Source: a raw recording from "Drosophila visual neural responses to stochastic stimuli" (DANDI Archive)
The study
The authors alter single cell types in the motion-detection circuit of the fly optic lobe and image direction-selective T4 (light edges) and T5 (dark edges) neurons, asking how the timing of excitatory and inhibitory inputs sets speed tuning. Mi4 is one of the inhibitory inputs to T4.

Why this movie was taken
It is one of many recordings, from flies with different manipulations and controls; nobody chose it for what it shows. A living female fly has Mi4 output blocked by tetanus toxin; T4 and T5 express GCaMP6f (brighter when calcium rises). Two-photon, 930 nm. Left: fluorescence, fixed contrast. Right: dF/F against each pixel's 25th percentile, -58.6% (black) to +1051.9% (white), dim pixels damped. First 780 of 12762 raw frames, 4 averaged per frame: 195 frames, about 0.31 s apart, 0 to 59.69 s, assuming 13 Hz (one header says 3 Hz). Visual stimuli were used in the session, but their content and times in this clip are not stored. Frames appear already motion-corrected; black margins and jumps can remain (34 raw frames were moved back). Stripes or uniform flicker are probably stray stimulus light. No scale; orientation uncertain.

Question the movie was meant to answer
With Mi4 output blocked, does calcium in T4 and T5 neurons change during the session, where and when?

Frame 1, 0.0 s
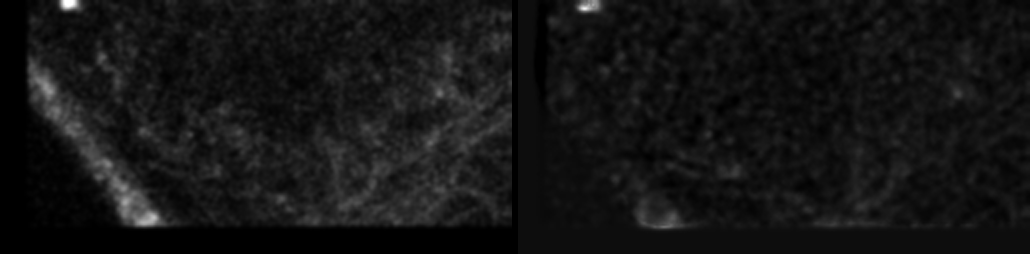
The system is the motion-detecting circuit of a living fly's optic lobe. T4 neurons gather input in the innermost medulla layer and T5 neurons in the first lobula layer; both send axons to the four lobula plate layers, one per preferred direction. From other work, T4 compares fast cholinergic excitation from Mi1 and Tm3 with inhibition from neighbouring points in space, including GABA from Mi4 and C3 (PMC8891015). Here tetanus toxin cleaves synaptobrevin in Mi4, so its vesicle release should fail while its wiring remains. T5 gets its main inputs from other cells, so it should be affected less directly. GCaMP6f reports calcium in T4 and T5 only, so Mi4's silence is not itself visible.

At the start, the labelled neurites appear mostly near their resting calcium. The brightest tissue is an oblique, lumpy band, which in close-up resolves into rounded profiles, probably packed terminals or dendrites of T4/T5, although its layer cannot be assigned. Fainter strands cross the tissue beside it, perhaps axons. The dF/F map is nearly dark along most of the band, so its brightness reflects baseline GCaMP rather than current activity. The exception is the band's end against the cropped border (its border end), roughly doubled over rest, which could be calcium, although tissue movement can mimic a rise there and in the compact spot at the opposite border.

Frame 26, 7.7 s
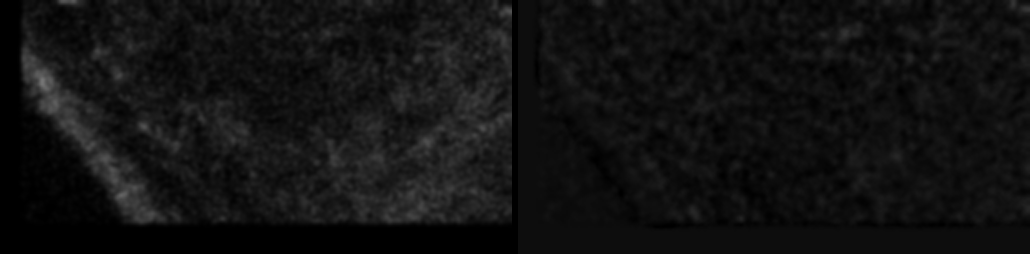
The T4/T5 neurites give a brief, widespread calcium response at the start and then settle to a quiet baseline. By 0.3 s the whole band has brightened, most at its border end, where signal more than triples over rest, and an arc of processes on the far side of the tissue lights with it. The rise peaks everywhere within about 0.3 to 0.6 s, halves by about 1.2 s and is nearly gone by 2 s.

Because dF/F fills the band's interior while its edge moves little at first, calcium explains this better than displacement; the sharp lines along the outer margin and cropped border at 1.2 s are displacement. Stray stimulus light outside the tissue stays flat, so leaking light is not the source. So synchronous a rise suggests a response to the start of the recording, such as the screen or scanning laser changing brightness, but that is a guess. The fast fall fits calcium clearance and GCaMP6f's decay.

From 2.5 to 7.7 s the band holds a dim, even glow with a nearly dark dF/F map, while strands drift in and out of focus. Loss of Mi4 inhibition therefore leaves no obvious sustained calcium rise here.

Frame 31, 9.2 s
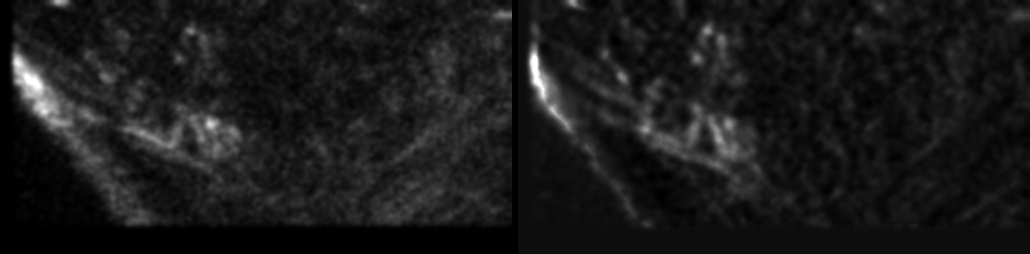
A local group of T4/T5 neurites becomes active here in a steep calcium response. Through 8.3 s these neurites stay near baseline, although a compact profile on the far side of the tissue flares at 8.3 s and fades. Faint beaded processes appear at 8.6 s, and by 8.9 to 9.2 s one end of the band, a thin neurite leaving it there and a branched tuft further into the tissue brighten steeply together; this is the band's neurite end, opposite its border end. The rest of the band barely changes, so this is not leaking light or a global rise.

Stray stimulus light outside the tissue does begin to climb at about 8.6 to 9.2 s, so the response starts as the screen brightens. T4/T5 arbors map visual space and neighbouring columns share input, so a light edge entering part of the visual field could drive it, which in other work excites T4 rather than T5 (PMC5582866).

A climb over about 0.6 s, to three times rest at the neurite end, fits calcium entry reported by GCaMP6f. Movement contributes: the tissue shifts outward, and the sharp dF/F line along the band's outer margin is probably displacement. Whether losing Mi4 inhibition enlarges this response cannot be told without a matched control.

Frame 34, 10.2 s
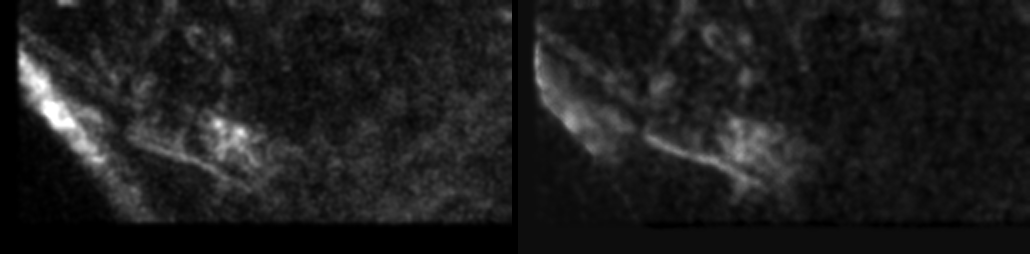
The T4/T5 response is now sustained and spreads through the arbor, so calcium rises in successive neighbouring neurites rather than in one fixed spot. In the band, the strongest signal starts at the neurite end at 9.2 s and is centred further along by 10.2 s, while the neurite end itself dims slightly. Each next stretch of the band reaches half its peak about 0.3 s after the one before. The thin neurite lights further along its length, and the tuft brightens steeply by 9.5 s, then extends deeper into the tissue as its first bright spots weaken.

Because these arbors map visual space, an edge moving across the eye would recruit neighbouring columns in this order. The stray stimulus light stays raised above its earlier dark level, which suits a light edge part-way across the screen, though what was shown is an inference. The tissue also drifts slightly in the same direction, but less than the active zone advances, and dF/F now fills part of the band's width rather than mainly tracing its margin. That strengthens the calcium reading, though a focal shift may still contribute. These neurites can clearly respond without Mi4 release; whether their timing is altered needs a control.

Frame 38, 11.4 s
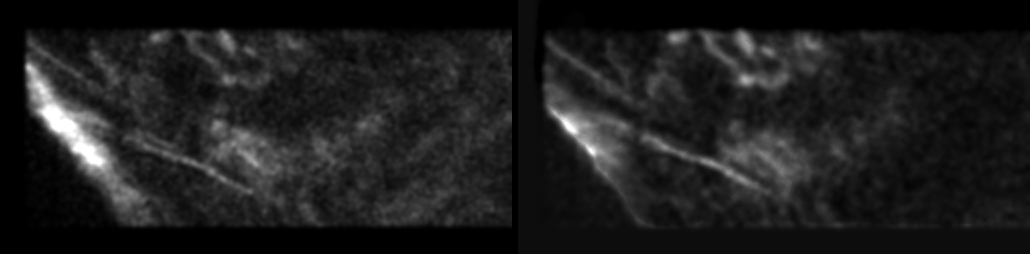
The T4/T5 response keeps advancing along the band, from the neurite end toward the border end. Successive stretches pass half their peak at about 10.5 and 10.8 s, and by 11.4 s the middle of the band is at its brightest, about five times rest, while the neurite end declines and the border end has only begun to rise. Calcium is therefore still entering new neurites as it clears from those recruited first, as expected if an edge keeps moving across neighbouring columns while the stray stimulus light stays raised.

The tuft loses its brightest beads after 10.5 s and becomes diffuse by 11.4 s, as faint signal appears beyond it, deeper in the tissue. The thin neurite beside it stays raised, so the arbor has not returned to rest.

The brain jumps between 10.5 and 11.1 s, and although the images are realigned, the focal plane may have changed. That limits the looping profiles at the edge of the tissue, which look sharper afterward, but it cannot easily explain an ordered advance in the band, whose edge moves little. The intense dF/F along its outer margin may still include displacement. Nothing here isolates an effect of silencing Mi4.

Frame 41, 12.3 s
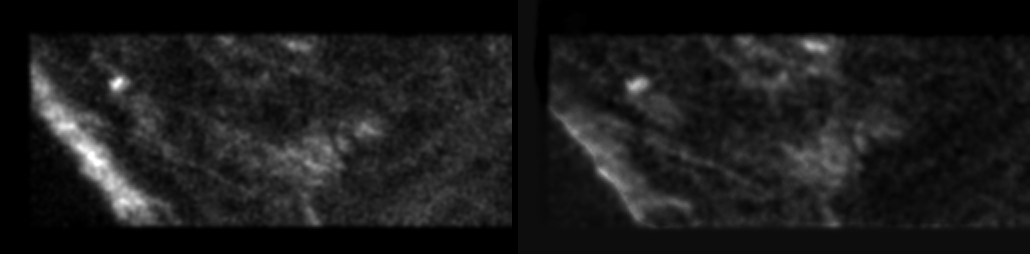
The T4/T5 response completes its passage along the band, declining where it was strongest and rising further along. The lumps nearest the neurite end lose intensity by 12.0 s and more by 12.3 s, while the border end, the last part recruited, peaks at 12.0 to 12.3 s. Over the same second, the tuft's activity moves away from the thin neurite, which fades, into deeper tissue. The band's outline stays nearly fixed after 11.7 s, so a sideways shift alone explains this poorly. Calcium decaying in some columns as it enters others fits best, probably because an edge is crossing the visual field: the sweep along the band takes about three seconds, and the stray stimulus light remains raised throughout.

A compact varicosity between the band and the looping profiles appears abruptly at 12.0 s, about fivefold over rest, and persists. That could be local calcium entry, but a fine process below the tuft sharpens simultaneously and the loops later blur, so a focal shift may contribute. Any effect of Mi4 silencing remains unresolved.

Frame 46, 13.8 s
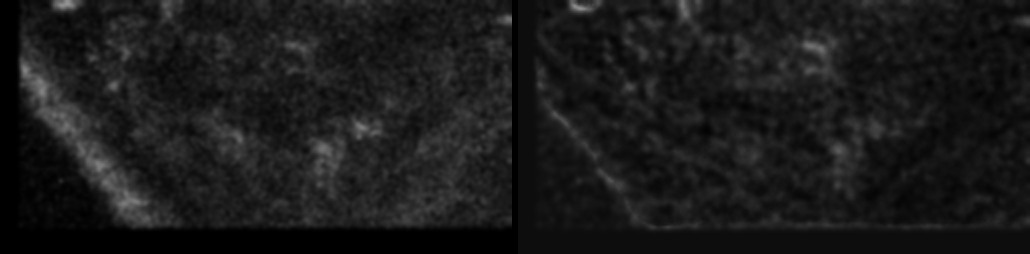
The T4/T5 response is ending: most neurites return toward resting calcium about 4 to 5 s after the first clear rise. The band declines steadily rather than abruptly, its middle losing about half its added signal every 0.6 to 0.9 s from 12.3 s, and by 13.8 s only about a fifth of that level remains. Its dF/F loses the broad interior signal, leaving mainly the outer-margin line already attributed to displacement. Calcium entry has probably stopped and pumps are restoring baseline, with GCaMP6f's own decay adding to the time. The stray stimulus light meanwhile climbs to its high level by about 13.5 to 14 s, so the neurites fall silent as the screen finishes brightening, as cells driven by a moving edge rather than by steady light should.

The tuft's deeper part outlasts the band: its core and supporting process stay distinct through 13.2 s, then weaken, leaving small spots. The compact varicosity survives the realigned jump at 12.6 s in the same place and nearly vanishes by 12.9 s with little further movement, which favours local calcium over focus, though not decisively.

These neurons can therefore recover without Mi4 release, but whether recovery is slowed needs a control.

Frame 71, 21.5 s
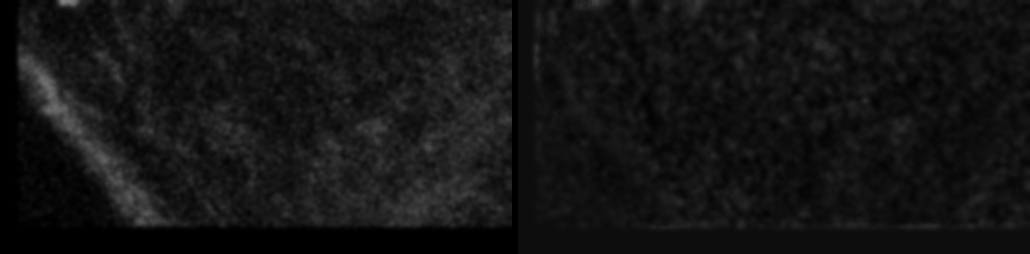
The T4/T5 neurites complete their recovery and then stay near resting calcium, with no second convincing response. The last spots of the tuft have nearly faded by 15.1 s, when faint strands and ring-like profiles remain raised. By 16.3 s dF/F is nearly flat across the tissue and stays low, apart from movement-like traces. The band keeps a dim, fairly even glow, as expected from GCaMP6f at resting calcium. Stray stimulus light stays at its high level from about 14 to 22 s, so these cells rest under a steadily bright screen: they reacted to the change, not to the light itself, as motion detectors should.

A sideways shift at 19.1 to 19.4 s offers a useful comparison: dF/F lines return along the band's outer margin, the cropped border and a thin neurite, yet the band's interior rises by no more than about half of rest before settling, and the tuft does not reappear. At 9 to 13 s the interior rose up to fourfold above rest, so displacement accounts for little of that signal, although a focal shift could still differ from this sideways one.

Without Mi4 release, these neurons therefore show no sustained runaway activity here, but possible changes in evoked timing remain untested.

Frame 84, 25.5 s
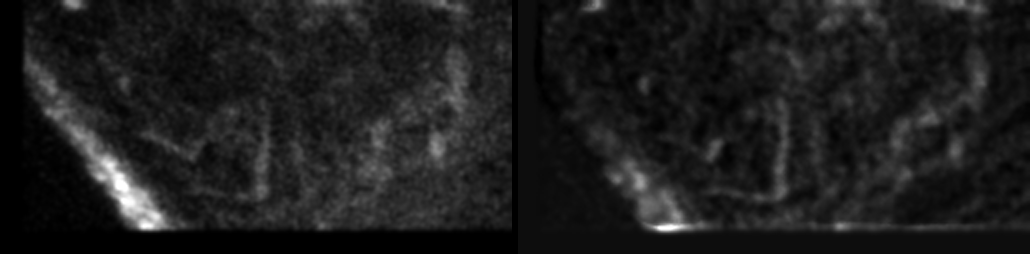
The T4/T5 neurites begin another clear calcium response, after roughly eight quiet seconds, and it recruits different parts of the arbor in turn. A varicosity, at the place where one flared at 12.0 s, and a long strand running parallel to the band brighten first, at 22.8 s, while the band stays at rest; they fade by 24.3 s. Separate fine processes then light up deeper in the tissue at 24.3 s and further from the band at 24.9 s.

In the band, the border end leads this time. It starts to rise by 24.6 s and is more than fourfold over rest by 25.2 s, and activity spreads to the middle by 25.5 s, while the neurite end stays at rest. This reverses the order of the first response. The outline moves little after 24.9 s and dF/F occupies the band's interior, so calcium entry fits better than displacement, except at the intense border line.

The stray stimulus light falls from about 22.5 s, so this response accompanies darkening, where the first accompanied brightening. A dark edge sweeping the screen would do this, and in other work it drives T5 rather than T4 (PMC5582866). That assignment is a guess. Changing focus may help reveal the looping processes at 25.5 s.

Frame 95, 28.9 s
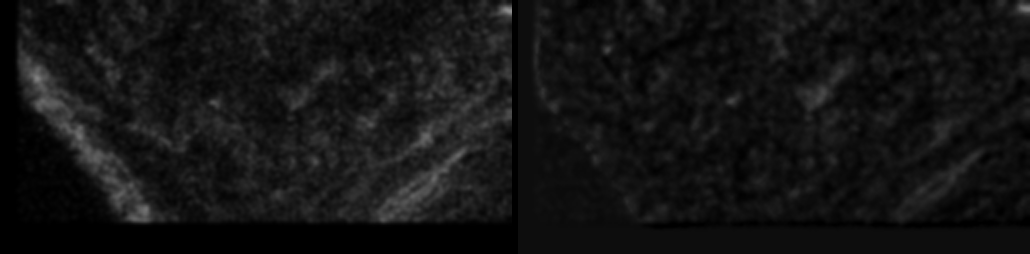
This second sweep-like T4/T5 response passes on through the arbor and ends. At the band's border end, each site is strongly active for only about a second, against roughly two to three seconds at most sites in the first response, and loses most of its added signal between 25.5 and 26.2 s while the outline moves little, so calcium clearance fits better than displacement. The middle of the band stays modestly raised longer, to about 28.6 s, and is near rest by 28.9 s; the neurite end hardly responds. Briefer or weaker drive could explain the difference, or different cells: the first response accompanied brightening, this one darkening.

Neurites elsewhere follow in order. The looping processes on the far side peak around 26.2 to 26.8 s, a bent process nearer the middle at 26.8 to 27.4 s, and the angled neurite beside the band is clearest from 27.7 to 28.6 s. Activity thus travels back toward the band's neurite end, as neighbouring columns would if an edge moved opposite to the first, although changing focus could contribute. The stray stimulus light has reached its dark level by about 26.5 s.

The parallel strands at 28.9 s coincide with a tissue shift, so they are probably newly in focus. Again, activity ends without Mi4 release.

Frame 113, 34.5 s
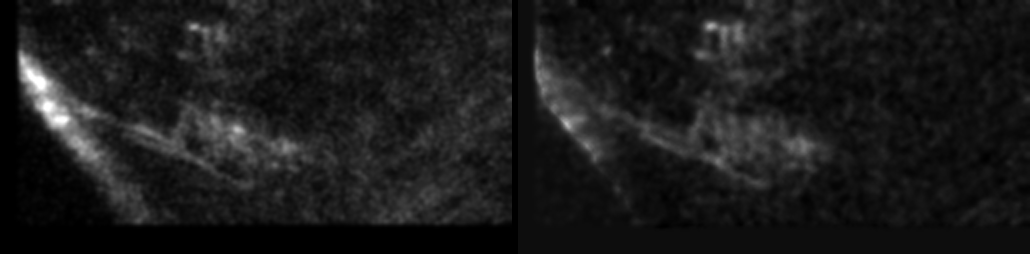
The T4/T5 neurites begin another calcium response after about four quiet seconds, starting again at the band's neurite end and advancing along it, as in the first. The band stays near rest through 32.6 s. The tissue then shifts outward at 32.9 to 33.2 s and back by 33.8 s, so the margin line and part of the early brightness are displacement. By 33.8 s, with the band back in place, its neurite end is nearly threefold over rest, and by 34.5 s several lumps further along are strongly active, while the border end does not change. As dF/F spreads into the interior, calcium entry explains this better than displacement or stray light.

A long, hooked process lights up along its length at 33.2 to 34.2 s, but its shaft fades by 34.5 s, when paired thin neurites and a dense tuft are bright. Activity may have passed between neurites, though a focal shift could swap them.

The stray stimulus light climbs again from about 33 s, just as it did at the first response. The same order under the same change fits a repeated light edge crossing neighbouring columns. Responses to brightening thus recur with Mi4 blocked; altered speed tuning remains untested.

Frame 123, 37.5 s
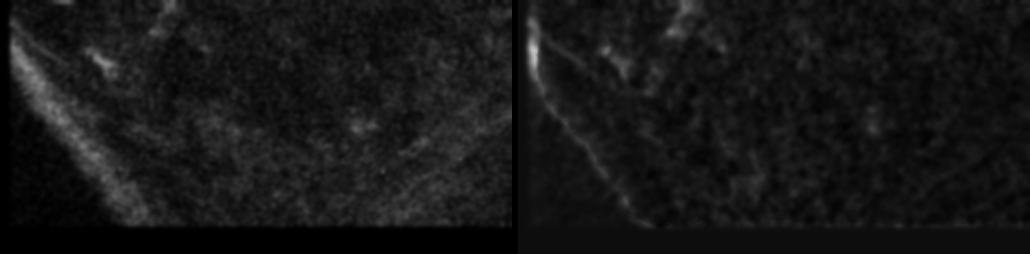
The third sweep-like T4/T5 response reaches its fullest extent and then ends, each site in the band being strongly active for about two to three seconds, much as in the first. Lumps further along brighten by 35.1 s while earlier ones stay bright, so activity expands here rather than passing as a narrow front. It does not go as far: the border end rises only weakly, peaking at 36.3 s, where it was strongly recruited in the first response. Beaded neurites beyond the tuft light up in the same step, and the looping processes near the tissue's edge are brightest around 35.4 s, which fits calcium entering more of the arbor.

The band stays bright to 36.3 s, halves by 36.9 s and nears rest by about 37.5 s, as the tuft fades too. Calcium clearance probably contributes, but the brain jumps at 36.6 s, so defocus may exaggerate the speed. The remaining margin line is displacement. A short process beside the band and a bent one near the edge appear by 37.5 s, either locally active or newly in focus.

The stray stimulus light levels off at about 37 to 38 s, so recovery again comes as brightening stops, without Mi4 release.

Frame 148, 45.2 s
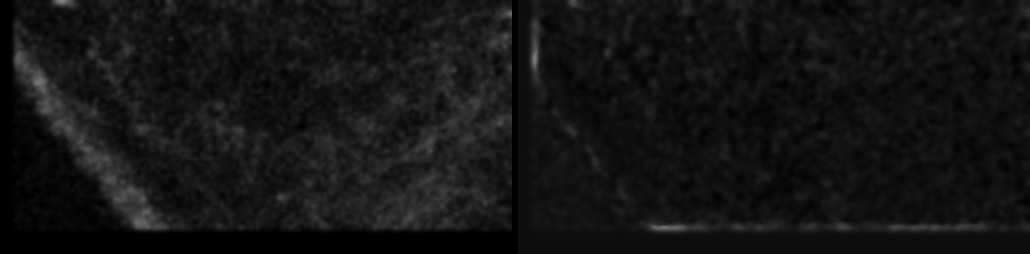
The T4/T5 neurites of the band finish recovering and then rest for about eight seconds, but one process elsewhere becomes briefly active. By 38.8 s the thin neurite beside the band and the bent process near the edge are lost from dF/F, while the short process keeps a weakened spot at one end until it too is near baseline by 40.0 s. It dims roughly in place, which modestly favours local calcium being cleared over a focal change. From then on the band holds an even resting glow with a dark dF/F interior.

At 42.2 s a long, curved process on the far side of the tissue lights up, is brightest at 42.5 s with its upper part nearly threefold over rest, and is almost gone by 43.1 s. Its neighbours and the band stay quiet, so a single neuron may have been active, perhaps spontaneously, although a sub-second focal shift could also reveal it. The stray stimulus light stays at its high level from about 38 to 46 s, so no brightness change explains it.

The parallel strands that sharpen at 41.2 s barely register in dF/F, so they are probably better focused rather than active. The lines at the tissue margins at 45.2 s are displacement. Without Mi4 release, these neurons can still hold a quiet baseline under steady light.

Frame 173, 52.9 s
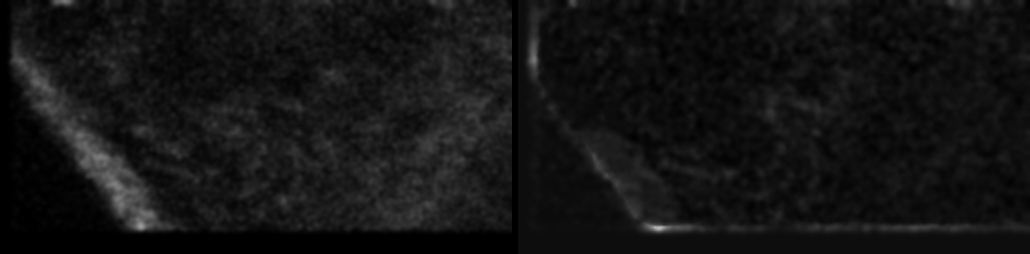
The T4/T5 neurites mount a fourth sweep-like calcium response after about eleven quiet seconds in the band, then decline toward rest. The band is still dim at 47.7 s, when only a small paired varicosity deep in the tissue is active. The border end leads, as it did at 24.9 s: it doubles over rest by 48.3 s and is more than fourfold by 49.2 s, along with branched and hooked processes beside it and a compact cluster at the opposite edge.

Activity then moves toward the neurite end as it weakens at the border end: stretches nearer the middle reach half their peak at about 50 s and at 51.7 to 52.0 s, and the middle peaks at 52.0 s. The neurite end stays at rest throughout. The stray stimulus light falls from about 46 to 50.5 s, so a response led by the border end again accompanies darkening, while those led by the neurite end accompanied brightening. A dark edge moving across neighbouring columns, acting mainly through T5, could cause this.

The branched processes keep their shapes while fading, which favours calcium clearance over a focal change, though brief blurring at 50.5 s shows some movement. By 52.9 s the band remains slightly elevated. Responses still recur and subside without Mi4 release.

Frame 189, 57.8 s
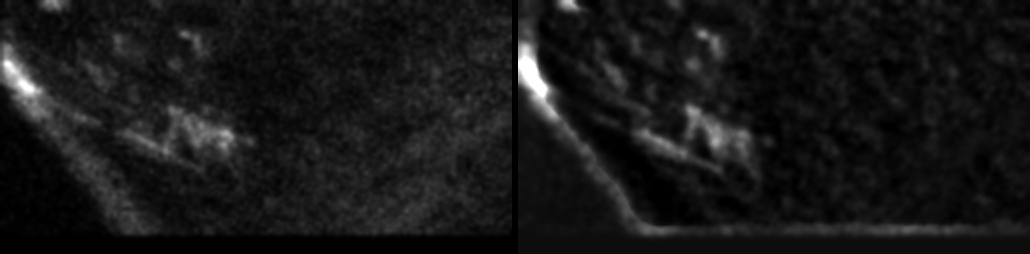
The T4/T5 neurites finish the fourth response, rest for about two to three seconds, then begin a fifth. The band's leftover elevation is mostly gone by 53.8 s and fully by about 55 s. A curved process deeper in the tissue is visible by 53.8 s and fades by 55.4 s, through either brief activity or focus. A forked process at the tuft's site is faintly raised by 56.9 s, while the band is still at rest.

By 57.8 s the band's neurite end, the thin neurite and the tuft are bright together, the combination that opened the first response. The rest of the band does not brighten in raw fluorescence, so this is local calcium entry rather than leaking light. The brain has also shifted outward, which explains the margin line and dark interior along the rest of the band.

The intervals between onsets run long, short, long, short, at about 15, 9, 15 and 9 s. The stray stimulus light starts rising again by about 57.8 s, so this onset, like those near 9 and 33 s, goes with brightening. A repeating sequence of brightening and darkening therefore paces these responses. Mi4's contribution still needs a control.

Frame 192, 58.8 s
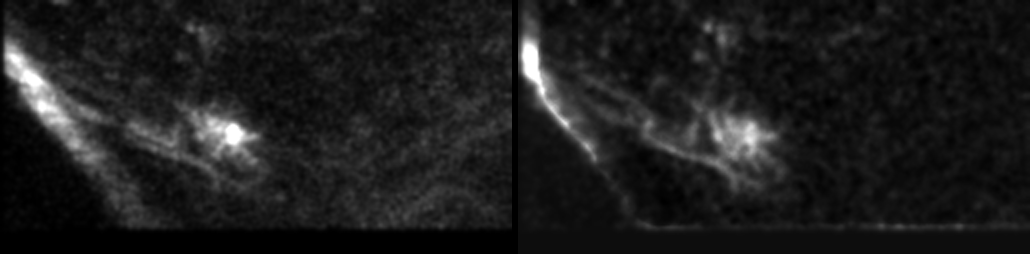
The fifth T4/T5 response builds as calcium rises in successive parts of the band. The lumps just past the neurite end brighten by 58.2 s, the next group by 58.5 s, and by 58.8 s the signal reaches well along the band. The first lumps stay bright, so the active zone expands rather than passing as a narrow front. The tissue shifts back inward at 58.8 s as the margin line thins, yet the band stays bright, so displacement alone does not explain the rise.

The tuft brightens in parallel around an intense varicosity, while fine branches and the thin neurite gain signal. Beads deeper in the tissue peak around 58.2 s and fade by 58.8 s, through brief activity or focus.

The first, third and fifth responses share this start at the neurite end and tuft, about 24 s apart, and each coincides with rising stray stimulus light; the second and fourth, also about 24 s apart, start at the border end as that light falls. A repeating cycle of light and dark edges is therefore the likely driver, with T4 probably dominating the former and T5 the latter. T4/T5 recruitment recurs without Mi4 release; altered speed tuning cannot be judged here.

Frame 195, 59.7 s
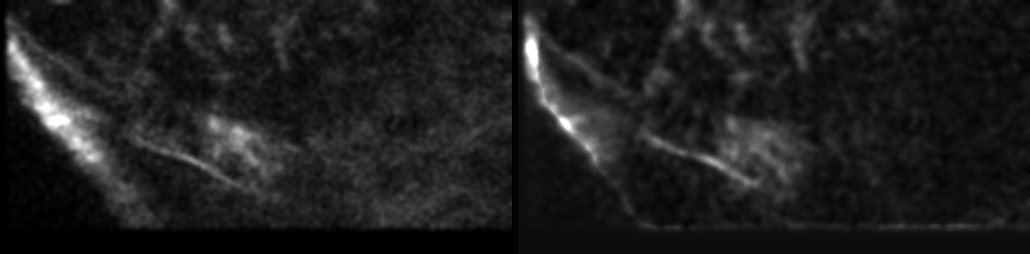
The fifth T4/T5 response moves further along the band while the tuft declines, so calcium is falling in some neurites as it rises in others. Between 58.8 and 59.4 s, the band's neurite end dims as lumps further along brighten. These lumps are brightest at 59.7 s, about fourfold over rest, when dF/F also reaches the band's inner edge, while the border end is still at rest. The shift of peak activity now resembles passing recruitment more than the pure expansion at 58.8 s, as in the first response, and the still-climbing stray stimulus light suits a light edge part-way across the screen.

The tuft's intense varicosity is weaker but distinct at 59.1 s and largely lost by 59.7 s, and its branches become diffuse, much as in the first response about two seconds after onset. Calcium clearance fits, but several short processes appear deeper in the tissue by 59.7 s, so a focal shift probably contributes. The thin neurite stays raised.

The clip ends mid-response, so recovery is unseen. T4/T5 activity recurs and subsides with Mi4 blocked, but its effect on timing or speed tuning needs exact stimulus records and matched controls.

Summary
T4 and T5 neurons compute the direction of moving light and dark edges. T4 compares excitation with inhibition, part of which normally comes from Mi4, whose release is blocked here. GCaMP6f reports calcium in T4/T5 neurites, which are mostly near rest, with one brief opening transient and five larger episodes.

At 0.3–0.6 s the whole band rises together, most at its border end, and recovers by about 2 s. The first sweep-like response (8.9–14 s) starts at the band's neurite end, with a thin neurite and a tuft, and takes about three seconds to reach the border end. The second (22.8–28.6 s) and fourth (48.3–55 s) start at the border end and spread only to the middle. The third (33.3–37.5 s) and fifth (from 57.5 s, unfinished at 59.7 s) repeat the first's start and direction. Stray stimulus light outside the tissue rises during the first, third and fifth and falls during the second and fourth. While it is steady, the band rests; one curved process lights briefly at 42.2–42.8 s. Movement and focus changes alter some fine processes and create margin lines.

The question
Partly. Calcium does change in the T4/T5 population with Mi4 output blocked: it rises locally, repeatedly and reversibly, up to about fivefold over rest, and in step with changes in screen brightness. At 11.4 s the neurite half of the band, the thin neurite and the tuft are raised; at 25.5 s the border half and angular processes deeper in the tissue are; at 45.2 s the band interior is quiet; at 59.7 s the 11.4 s pattern has returned. A control fly with unmanipulated Mi1 shows local sweeps on a similar timetable, so such responses are not peculiar to Mi4 block. The label does not separate T4 from T5, exact stimuli are not stored, and the imaged region differs between flies, so the movie does not show what Mi4 silencing changes, including speed tuning.

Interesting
1. The responses follow a stimulus cycle of about 24 s. Light outside the tissue rises at about 9–14, 33–38 and from 57.5 s, and falls at about 22–27 and 46–51 s, and nearly the same light curve appears in another fly's recording. An internal rhythm is therefore unlikely. The opening transient comes while this light is flat and is nearly simultaneous everywhere, so it more likely marks the start of recording. Confidence: high for stimulus locking, low for the opening cause. Test: align all 12762 frames with stimulus logs.

2. Brightening and darkening engage opposite ends of the band, in opposite order. Light edges acting through T4 and dark edges through T5 (PMC5582866), moving in opposite directions, would explain it; different screen positions could too. If so, T4 still responds strongly without Mi4. Confidence: high for the reversal, moderate for the cause. Test: present light and dark edges in each direction separately and map receptive fields.

3. Responses to the same change are not identical: the border end joins strongly in the first but weakly in the third, and sites there stay active about 1 s in the second against 3 s in the fourth. Different edge speeds or directions, or focus, could cause this. Confidence: high for the difference, low for the cause. Test: volumetric imaging with a calcium-insensitive red marker over repeated identical edges.

